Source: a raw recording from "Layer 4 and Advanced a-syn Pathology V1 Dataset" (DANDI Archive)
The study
Alpha-synuclein preformed fibrils, which seed Lewy-like aggregates, were injected into mouse primary visual cortex (V1). Neuronal calcium was then imaged in vivo, in layer 4 at 3-6 months after injection and in a second mouse line at a more advanced stage.

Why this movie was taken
It is one of many runs in the collection, not chosen for its content: a spontaneous activity run in live Scnn1a-Cre:GCaMP8s mouse 1151, 3 months after injection. The file does not say whether this mouse got fibrils or was a control. GCaMP8s, mainly in layer 4 excitatory neurons, brightens when they fire; it does not label aggregates. Left: fluorescence, fixed contrast. Right: dF/F in the same field against each pixel's 30th percentile in this clip, 0% (black) to +105% (white); fine speckle is noise and embossed edges are tissue motion. Single imaging plane at 10 Hz; 4 raw frames averaged per movie frame (0.4 s), which blurs fast events. The clip is 150 frames, 0-59.6 s, an excerpt (raw frames 1454-2053 of 3000), rigidly aligned and smoothed. Spatial scale and orientation are not recorded.

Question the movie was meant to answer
What activity do neurons in this V1 field show during a spontaneous run, in which cells, when, and how coordinated is it?

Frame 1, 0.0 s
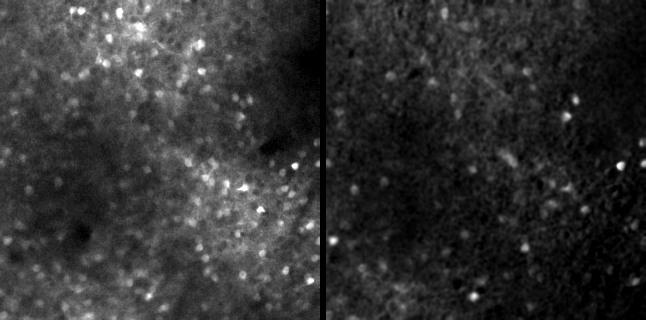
Layer 4 excitatory neurons of mouse V1, the main cortical targets of visual thalamic input, are being watched through GCaMP8s. When a neuron spikes, voltage-gated channels admit calcium, the sensor binds it and brightens, and the signal falls as the cell clears calcium. These neurons also excite one another and are restrained by inhibitory interneurons, which this Cre line should mostly leave unlabelled. The spontaneous run asks what this circuit does without a patterned stimulus: sparse independent firing, shared bouts, or both. In other work, alpha-synuclein seeding can disturb synapses and excitability, but this mouse's treatment is unknown, so no pathology can be inferred.

Small round somata sit in glowing neuropil, densest in two patches, while the dark gaps are probably vessels or their shadows. Activity at the start is sparse: a minority of scattered somata stand above their own baseline, most strongly one near the right edge, with a nearby pair, one at the opposite edge and a few lower down. Most neighbours stay near baseline, so the local population is not firing together. Several of the brightest somata in the upper patch show little dF/F, so their brightness probably reflects expression or resting calcium. The elongated signal in the close-up may be a neurite or out-of-focus cell. One frame cannot tell whether active cells are rising or decaying.

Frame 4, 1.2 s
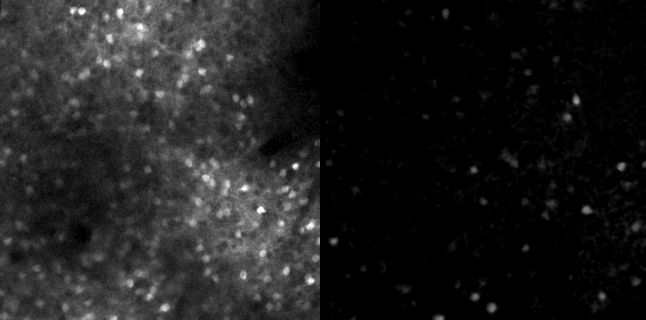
Spontaneous firing in layer 4 stays sparse, but its membership is turning over. The right-edge neuron and the left-edge one lose dF/F over the interval, as does the lower member of the upper-right pair, while its upper member holds, so at least some of the cells active at the start were already decaying as they cleared calcium. Meanwhile, from 0.8 s, a few separated somata along the lower border rise from near baseline, and another in the lower-right patch is brighter by 1.2 s. These onsets fall close together, which could reflect weak shared input or chance; most neighbours do not join.

The diffuse signal between somata also falls by about a tenth, most sharply between 0.8 and 1.2 s. Bright somata that are not firing lose far less at that step, so a uniform light-level change is unlikely; a drop in pooled axonal and dendritic calcium is the likelier cause, though a small focus shift could contribute. Scattered fluorescence would carry such a drop into the dim regions. The fading somata had been declining smoothly before it, so their calcium clearance looks real.

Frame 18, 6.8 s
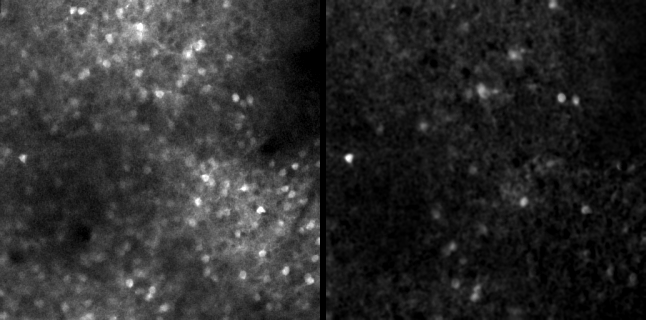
Layer 4 passes through a quiet spell, then becomes more widely active. The cells that fired along the lower border and in the lower-right patch lose most of their signal within about 2 s, as expected if calcium is cleared without much further spiking. A different neuron near the left edge starts climbing by about 3 s and is strongly active by 6 s, suggesting repeated firing rather than one brief spike. In the upper-right pair, the upper cell remains intermittently elevated while the lower one has gone quiet; a third cell, just to its left, joins instead, climbing from about 3-5 s. These two now form a side-by-side pair, perhaps through shared input.

At 6.8 s several separated central and upper somata brighten, one with an apparent process, while neuropil signal rises broadly. Several bright upper somata stay near baseline, appearing as dark holes in this haze, which argues against a simple light-level change and for pooled dendritic and axonal calcium. The tissue has also shifted slightly, however, so a focus change may contribute. Possibly a shared, partial recruitment is beginning.

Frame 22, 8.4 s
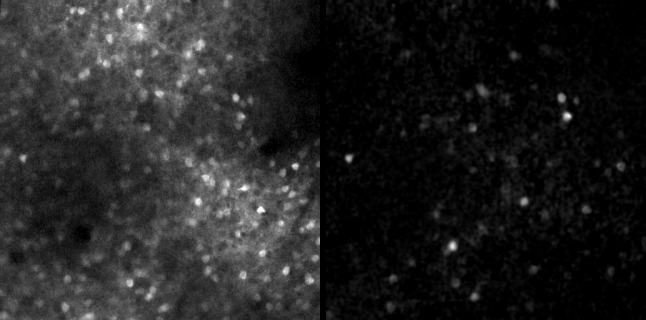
Layer 4 returns to scattered firing handed from cell to cell, so the broad recruitment I suggested at 6.8 s did not develop. Most of the neuropil rise is gone by 7.2 s, with only a weaker, brief return at 8.0 s. A short burst of shared synaptic activity remains the likelier cause, because bright inactive somata barely follow it and the tissue does not visibly move at 8.0 s, though a small focus change cannot be excluded. The somata that brightened centrally and above fade over a second or more; this persistence supports real calcium transients in those cells.

Meanwhile, other neurons join at different times. The cell just below the upper-right pair, which had been active and fading at 0 s, fires again: it rises from 7.6 s and is among the most active by 8.4 s, while the pair's right-hand member fades and its partner stays elevated. A lower central neuron also climbs, probably through added spikes, and a small central soma appears at 8.0 s. The left-edge neuron finally declines, suggesting its firing has slowed. Neighbours peaking at different times argue against one common drive.

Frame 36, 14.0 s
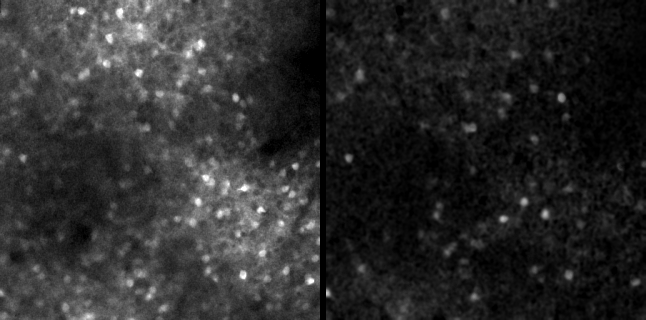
Layer 4 keeps firing through a small, changing set of neurons, and some now stay active for seconds while others fire briefly. The lower central cell and the one below the upper-right pair fall to about half their peaks or less by 10.4 s, so their spiking has slowed enough for calcium clearance to win. A soma at the left side of the lower-right patch strengthens instead at 9.6 s, stays high until about 12.4 s, then declines. Such a plateau probably needs repeated spikes.

Two nearby cells follow different courses: one jumps from near baseline at 11.6 s to its peak at 12.4 s, while the other creeps up from about 10 s and is strongest near 13.6 s. All three overlap, which could reflect recurrent excitation or shared input, but their staggered onsets argue against a single synchronous trigger. The upper-right pair's left member remains elevated throughout, and the left-edge cell persists weakly, so its decline was incomplete.

Diffuse signal rises at 12.0 and 14.0 s but is low at 13.2 s. Pooled neuropil calcium could produce this, but these rises come without broad somatic firing and are not secure evidence of population bursts.

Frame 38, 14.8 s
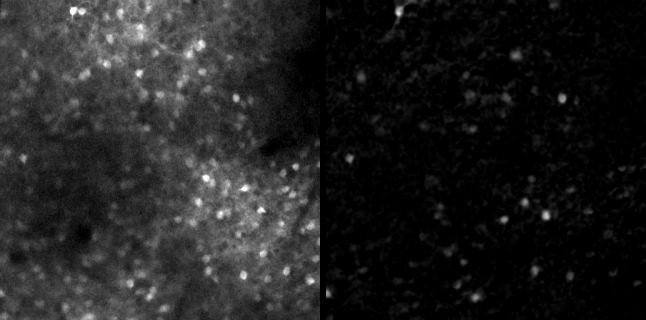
One layer 4 neuron at the upper border suddenly fires hard. Its soma is near baseline through 14.4 s, but by 14.8 s it is among the most active cells in the field, and thin processes leaving it light up too. Calcium has therefore risen in soma and neurites within one 0.4 s frame, most likely because a burst of spikes spread back into the proximal dendrites, although one of the processes could be an axon. Its immediate neighbour, almost touching it, shows no comparable rise, so the burst looks private to that cell.

Elsewhere turnover continues: two cells near the lower border strengthen from 14.4 s, another nearby fades, and an upper soma rises. The left-edge cell, the upper-right cell and the lower-right trio remain active. Diffuse signal drops abruptly at 14.8 s, probably with a focus or motion change, so modest dimming of other somata is not secure evidence of reduced firing.

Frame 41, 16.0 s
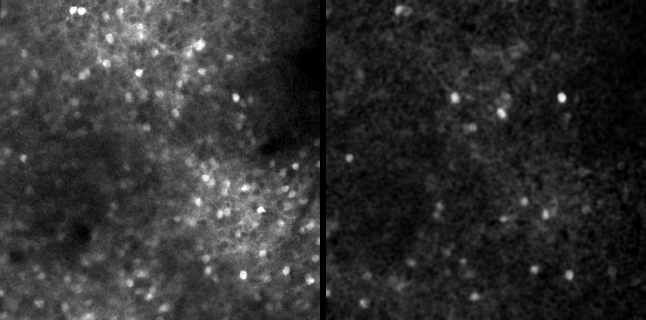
Layer 4 recruits several new neurons within about 0.8 s, while the upper-border burst runs down. That cell peaks near 15.2 s and then fades, and its neurites drop out by 15.6 s, before the soma. Thin processes clear calcium quickly because of their large surface relative to volume, but a focus shift could also have removed them from the plane. Its touching neighbour shows only a weak, brief rise at 16.0 s, when the surrounding neuropil is also at its brightest, so it is not secure firing and the burst still looks private to the first cell.

In the upper centre, one soma starts at 15.6 s and is strong by 16.0 s, when a second flares from near baseline to about 65% within one frame. The upper-right cell climbs again, probably with added spikes, and a lower-border cell jumps at 15.6 s. The lower-right trio weakens slightly. These clustered onsets hint at partial shared recruitment. Diffuse signal rises too, perhaps from neuropil calcium, though even quiet somata brighten at this step, so focus change probably contributes, and most somata do not join.

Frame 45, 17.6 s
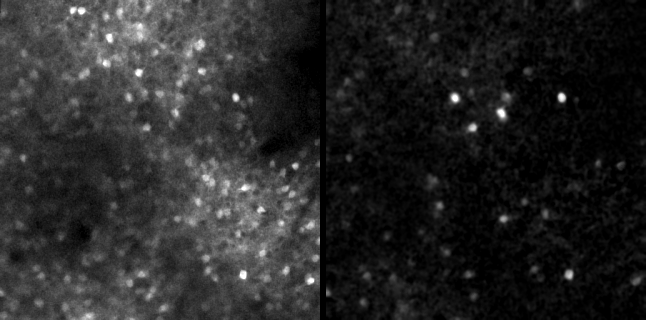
A small group of upper-central layer 4 neurons moves into sustained activity while much of the surrounding firing runs down. The two cells recruited by 16.0 s strengthen further and stay high through 17.6 s. A third, between and just below them, climbs from weak to strong by 16.8 s and also holds. Plateaus this long probably need repeated spikes, though the brightest cells are near the display limit, which could hide changes in rate. Staggered recruitment followed by overlap fits recurrent excitation or shared input of differing strength, but coincidence is possible. A faint strand between the brightest cell and a weaker one above it shows briefly around 16.8 s, perhaps a dendrite.

The upper-right cell remains active. The upper-border pair fades by 16.8 s, and the left-edge cell and one lower-border cell weaken, but the lower-border cell that jumped at 15.6 s keeps strengthening through 17.6 s. Within the lower-right trio, two members decline while the third rises again, so these neighbours are still on separate schedules. Diffuse signal falls from 17.2 s; the central plateaus persist through it.

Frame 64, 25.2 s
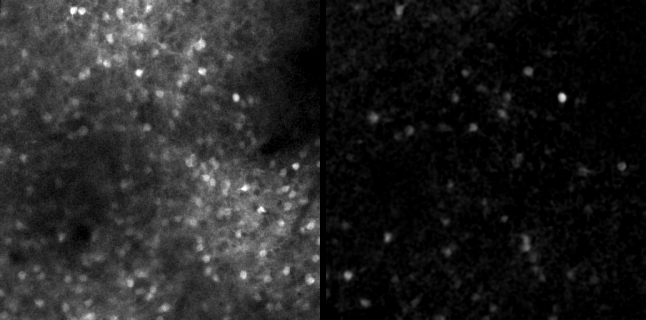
The upper-central layer 4 ensemble winds down over about six seconds, but not smoothly. All three members drop by about a third by 20.0 s. One, the upper-left of the three, then fires a second bout, back above 80% at 20.8-21.2 s, before fading, while the other two decline more gradually; all are weak by 24.0 s. GCaMP8s itself can fall by half within about 0.2 s in fly neurons (PMC10060165), so so slow a decline probably reflects spiking that thins out, with each cell stopping on its own schedule. Two weakly active somata just above the group strengthen as the plateaus fade, one peaking near 20.4 s and the other near 22.4 s, again favouring staggered rather than synchronous drive.

The upper-right neuron shows a distinct second bout: it falls by 21.6 s, stays low until 23.2 s, then is intense at 24.0 s and still high at 25.2 s. The central cells do not rebound with it, so it is not locked to them.

In the lower-right patch, a row of small spots appears by 18.8 s and is weaker by 24.0 s; it could be neighbouring somata or a beaded dendrite. Scattered cells toward the left and lower border also take turns. The textured haze at 22.8 s is at least partly tissue motion, not a secure population burst.

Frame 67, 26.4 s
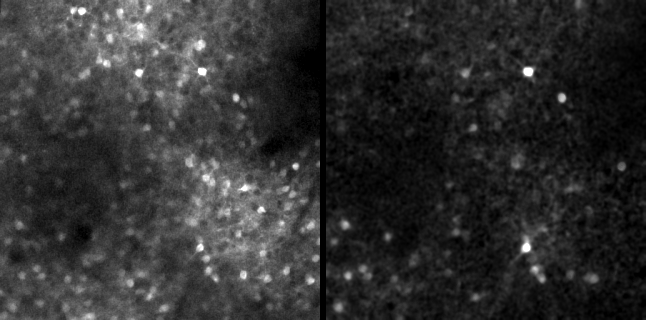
Two well-separated layer 4 neurons escalate together, as tightly timed as the upper-central pair at 16.0 s but much farther apart. One lies just above and to the left of the upper-right cell, the other at the left edge of the lower-right patch. Both are modestly active at 25.2-25.6 s, climb sharply by 26.0 s and are stronger still at 26.4 s, probably because spikes arrive faster than calcium is cleared. Fine processes light up around both somata, consistent with bursts invading proximal dendrites.

Several cells along the lower border and left side also rise, one of them already by 25.2 s, as do two small somata just below the lower neuron, while the upper-right neuron largely holds. Shared input recruiting a subset is plausible, but one coincidence cannot establish it.

Diffuse signal rises from 26.0 s, more in the upper and lower-right tissue than in the dim left-central region. That unevenness fits neuropil calcium, and bright inactive somata follow it only half as strongly, though a focus shift could also sharpen the processes. Most somata still do not join.

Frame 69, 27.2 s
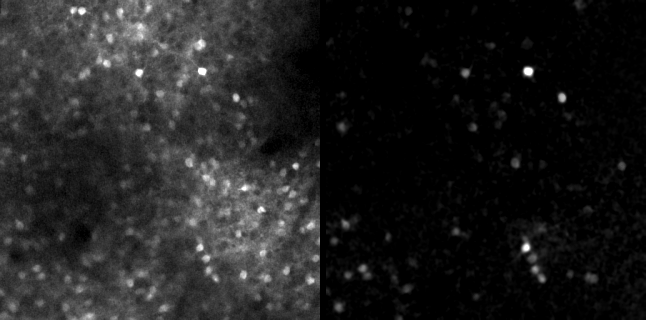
The two strongly active layer 4 neurons outlast the diffuse activity around them. Both hold near the display limit through 27.2 s: the lower one looks slightly dimmer only because its surrounding neuropil has dimmed, and it keeps its full contrast against that background, so their bursts are still running together. The upper neuron's fine processes largely vanish at 27.2 s while its soma persists; faster calcium clearance in thin neurites could explain this. Diffuse signal falls by about 8% at the same step, even in the dim left-central tissue, but bright inactive somata barely change and the tissue does not move, so a light-level change is unlikely and a fall in pooled neuropil calcium fits better; a small focus change remains possible.

The upper-right neuron strengthens at 26.8 s and is still active at 27.2 s, probably with added spikes. Below the lower neuron, another spot strengthens, completing a short chain. Each matches a separate round body in the fluorescence, which favours neighbouring somata over the beaded dendrite suggested earlier, perhaps sharing local input. A faint left-edge soma also appears; most others stay near baseline.

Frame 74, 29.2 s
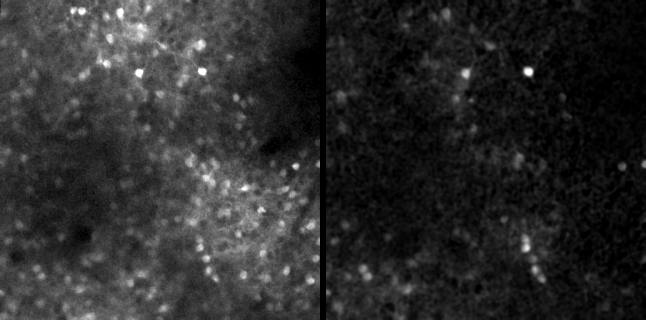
The paired bursts now separate: the upper layer 4 neuron keeps firing while its lower partner runs down. The upper soma stays near the display limit through 29.2 s, apart from a dip around 28.4-28.8 s, so it is probably still spiking repeatedly. The lower soma starts to decline at 27.6 s and has lost about a third by 29.2 s, which suggests that its spiking is thinning out and makes shared drive throughout the bout less likely. The upper-right neuron ends its second bout, falling from 27.6 s to near baseline by 29.2 s.

Along the lower chain, cells follow separate courses. One member peaks near 28.0 s and then weakens, while the soma touching the lower neuron strengthens by 29.2 s. This supports distinct neighbouring cells, perhaps with common local input.

An upper-central neuron that has been moderately active since about 26.4 s continues at 29.2 s, now with a weaker soma just below it rising and a right-edge cell becoming prominent. Neuropil signal jumps by about an eighth at this step and fine processes appear, while bright inactive somata hardly change, so pooled neuropil calcium is the likelier cause; a slight shift means the weakest of these rises may still partly reflect focus.

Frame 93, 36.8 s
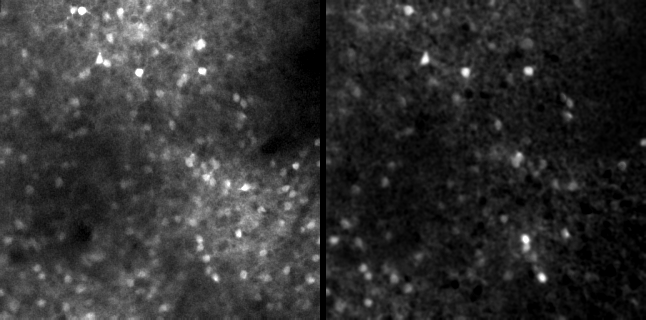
Layer 4 firing is exchanged among several long-lasting cells, with no field-wide synchrony. The upper neuron of the former pair stays intense through 31.6 s, dims to about half by 35.6 s without going silent, and is climbing again by 36.8 s. Its lower partner does the reverse: it keeps fading until about 30.8 s, peaks again near 34 s, then falls by 36.4 s. So the run-down I described was only a lull, and their opposite courses further weaken a shared drive. Farther down the chain, the bottom cell climbs to a plateau while one of those between fades, and the soma touching the partner is intense from 34.4 s, again suggesting individually timed spiking.

The upper-central neuron holds and strengthens, so its long plateau is real; the soma below it peaks around 32-34 s, then fades. A lower-left cell fires most strongly from about 31.6 to 34.4 s.

An upper-left neuron switches on at 34.8 s and flares to near the display limit by 36.4-36.8 s. Its tapered outline suggests a soma with a calcium-filled proximal dendrite, consistent with a spike burst. Its touching neighbour weakens. Motion texture makes weaker lower-right changes insecure.

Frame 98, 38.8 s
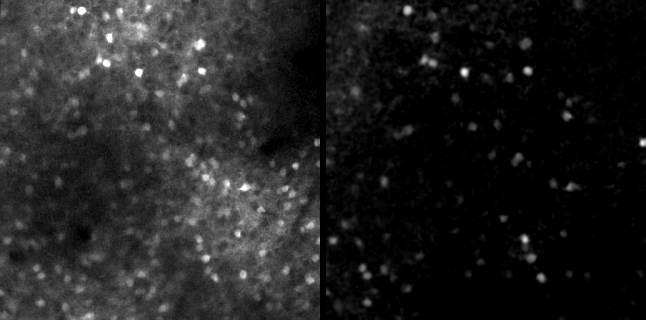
Two touching layer 4 neurons at the upper left peak in sequence. The tapered cell, active since 34.8 s, stays near the display limit through 37.2 s, then fades over a second or more, while at 37.6 s its neighbour jumps from weak to among the brightest cells. The neighbour has lost nearly half its rise by 38.8 s, so its burst was brief, whereas the tapered cell is still elevated. Their opposite changes rule out simple signal spill between them. The lag of about 0.4 s or more is far longer than a direct synaptic delay, so slow shared drive or chance is likelier than one cell directly triggering the other.

The upper-central neuron remains intense, probably through repeated spikes, and a fine process shows briefly around 37.2-37.6 s. The upper neuron of the former pair surges again, peaking near 37.6 s, and the right member of the upper-border pair climbs to a peak at 38.4 s. Along the lower chain, the top and bottom cells run down as the one between strengthens by 38.4 s. The right-edge cell climbs from 38.0 s, and an upper soma appears at 38.4 s.

Diffuse signal falls by about 7% across the field at 38.8 s without tissue movement and with half that loss in bright inactive somata. A dip in pooled neuropil calcium is likely, with focus still possible, while the strongest somata keep firing through it.

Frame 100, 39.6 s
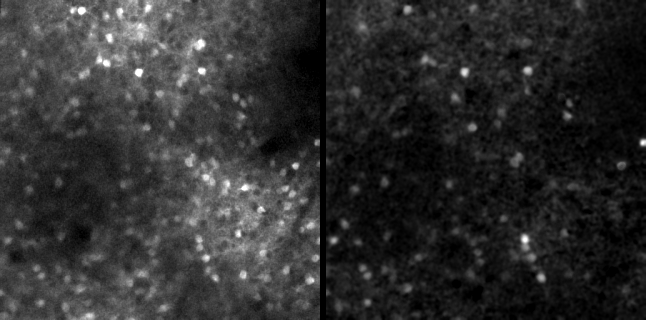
Layer 4 settles back to a few persistently active neurons while several brief responders run down. The upper-central and right-edge cells remain strongly active through 39.6 s, probably with continued spiking, although the upper-central cell dims slightly. The upper neuron of the former pair has fallen well below its 37.6 s peak but is still firing; the upper-right neuron below it is silent. In the lower chain, the top cell strengthens again as the middle one fades and the bottom one dips and begins to recover, another exchange among neighbours on separate schedules.

The right member of the upper-border pair and both touching upper-left cells lose signal, one of the touching pair more than the other. A rounded soma above the former pair's upper neuron and an angular one in the lower-right patch also fade, mostly after 39.2 s. Diffuse signal rises at that step, so a light-level change cannot explain these declines; thinning spikes and calcium clearance fit better, though a focus shift remains possible.

A soma near the right edge and one at the lower left emerge at 39.6 s, too late to confirm as recruitment. The field-wide haze returns within one frame, about 12% brighter, with no measurable tissue shift and little change in bright inactive somata. That favours neuropil calcium, but without broad somatic firing it is not a population burst.

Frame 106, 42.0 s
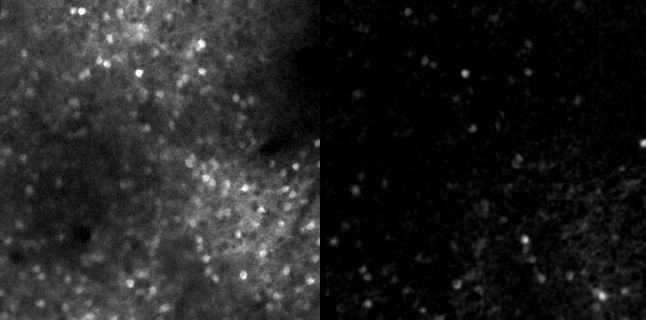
Layer 4 firing begins to wind down in many cells at once. The upper neuron of the former pair falls from 40.8 s, and from 41.6 s the upper-central cell, the lower chain's top cell, the right member of the upper-border pair and several lower-left cells all drop together, so slowing of their firing now looks shared. Until then the top chain cell and the right-edge cell had stayed near the display limit, suggesting continued spiking. A soma just above the former pair's upper neuron rises by 41.2 s as that cell fades, another turnover between neighbours.

In the lower chain, the bottom soma strengthens again at 40.0 s, and for about a second several members are active together beneath the intense top cell. They then run down unequally, which fits partly shared local input with individual spiking.

At 42.0 s a soma near the lower-right border and one along the lower border brighten abruptly against a field-wide drop in diffuse signal, so a general brightening cannot explain them. They are probably new bursts, although tissue motion still textures the lower-right patch. Neuropil loses about a tenth at this step while bright inactive somata hold steady, so the falls elsewhere are more than an imaging change: they probably mean less firing and less synaptic calcium.

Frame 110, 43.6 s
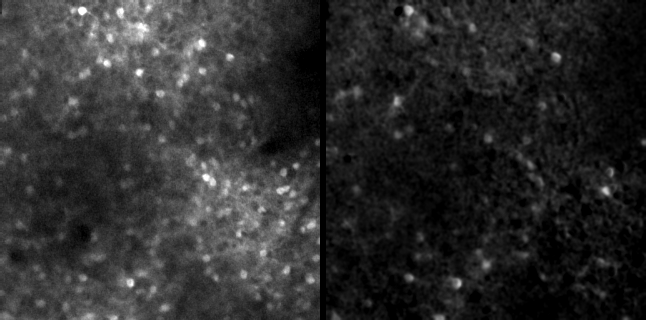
Layer 4 completes a joint wind-down, then a few other cells fire. Of sixteen neurons clearly active from 38 to 41 s, about three quarters have lost more than half their signal by 42.8 s, including the upper-central cell and the lower chain's top cell; the right-edge cell declines alongside them. This is the tightest shared change so far and it is an offset, not an onset. Withdrawal of common excitation or a rise in inhibition could cause it, but neither is reported here. The two cells that brightened at 42.0 s weaken, so those bursts were short.

At 43.2 s diffuse signal rises with several scattered somata, and by 43.6 s the active set looks different. The left cell of the upper-border pair appears dark, but its fluorescence only stays near its ordinary quiet level while the neuropil around it brightens; it has neither vanished nor clearly moved out of the plane. Sideways shifts are under one soma width, though fine texture changes a little at 43.6 s, so some focus change may exaggerate weak rises.

The best candidates for real bursts are an angular upper-left soma, a lower-right patch cell, a lower-border cell and one above the upper-right neuron, each stronger at 43.6 than 43.2 s. Arousal could raise neuropil activity, but behaviour is not shown.

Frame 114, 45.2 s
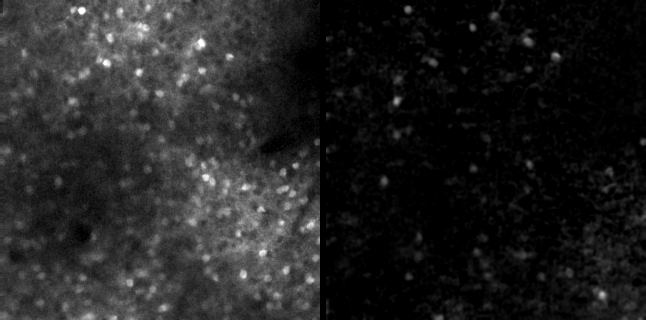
Layer 4 returns to sparse, staggered firing, and the cells recruited at 43.6 s part ways. The angular upper-left soma peaks at 44.0 s and then declines over more than a second; its profile is compact, so this was probably a real spike burst followed by calcium clearance. The left cell of the upper-border pair stops looking dark as the surrounding haze thins, as expected for a neuron that was simply quiet.

The lower-right patch cell peaks at 44.0 s and, with the lower-border cell, fades by 44.4 s. Each falls over successive frames, which favours short bursts over a sudden change of plane. The cell above the upper-right neuron dims, then rises again at 45.2 s, with another soma toward the centre strengthening alongside it.

Other somata take turns: an upper one and a central one emerge at 44.4 s, one farther left at 44.8 s, and one near the lower-right corner, which also fired at 42.0 s, jumps again at 45.2 s. That last rise opposes a field-wide diffuse drop, favouring true firing. Most of the neurons that were active from 38 to 41 s have not returned, so the shared wind-down was not a momentary dip.

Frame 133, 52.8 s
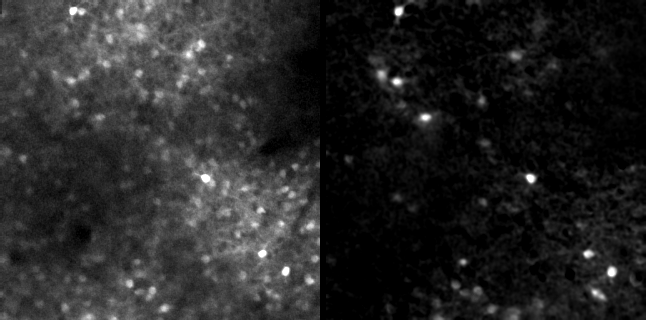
Layer 4 now runs on a different set of neurons. None of the sixteen cells active from 38 to 41 s is among those active from 46 to 50 s. Former leaders such as the upper-central cell and the chain's top cell sit at the same quiet level they had early in the clip, so they have probably stopped firing rather than left the plane. Neuropil signal is at its lowest from about 48 to 52 s, yet single cells still fire hard: the lower-right corner neuron stays intense until about 49.6 s and then declines slowly, the left upper-border cell flares from 46.4 s, and a central soma just left of the lower-right patch peaks near 47.2 s and mostly fades by 48.8 s.

Upper-left neurons then engage in a staggered order. One, active since about 47 s, strengthens steadily from 49.6 s, its left neighbour rises more weakly, and a third just below climbs between 50.4 and 52.0 s. Diffuse signal is low, so a general brightening cannot explain these rises; repeated spiking, perhaps under shared or recurrent excitation, fits better.

Lower-right cells climb from about 51 s. By 52.8 s they are stronger, a cell at the upper edge of the lower-right patch is intense and the left upper-border cell fires again, having jumped at 52.4 s. This looks like wider partial recruitment. Textured haze returns too, so motion may exaggerate weaker rises. Most somata still do not join.

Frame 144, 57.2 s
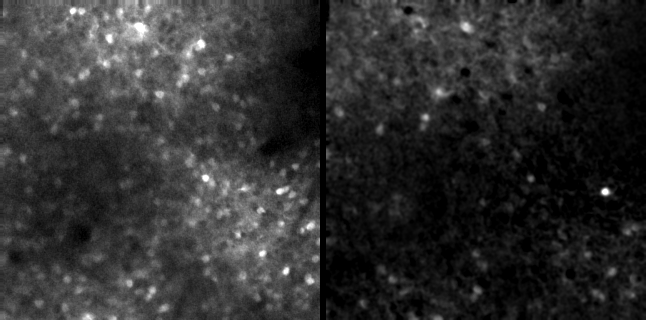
The overlapping layer 4 activity proves real, then unwinds cell by cell. At 54.4 s the haze is nearly gone, yet the left upper-border cell, upper-left group, the cell at the upper edge of the lower-right patch and the lower-right pair remain active, so motion did not create that recruitment. The highest upper-left neuron is already declining, and the weaker lower-right cell drops sharply by 54.8 s. The patch-edge cell and the stronger lower-right cell fade mainly after 56 s, probably as spiking slows on separate schedules.

New cells take over locally. A soma touching the lowest upper-left neuron joins by 55.2 s, then both fade, which fits shared local input. A lower-border cell peaks around 54.8-55.2 s, while a neuron toward the right edge goes from baseline to near the display limit at 55.2 s and stays intense through 57.2 s, probably through repeated spikes.

The left upper-border cell fades to near baseline between 56.0 and 57.2 s as its burst ends. The dark spot beside it is the pair's right member, a bright but inactive soma that does not rise with the surrounding neuropil; the other dark soma-sized holes probably include similar quiet cells. The upper-field haze therefore looks like neuropil calcium, though tissue motion also grows here and the new upper somata are not yet secure.

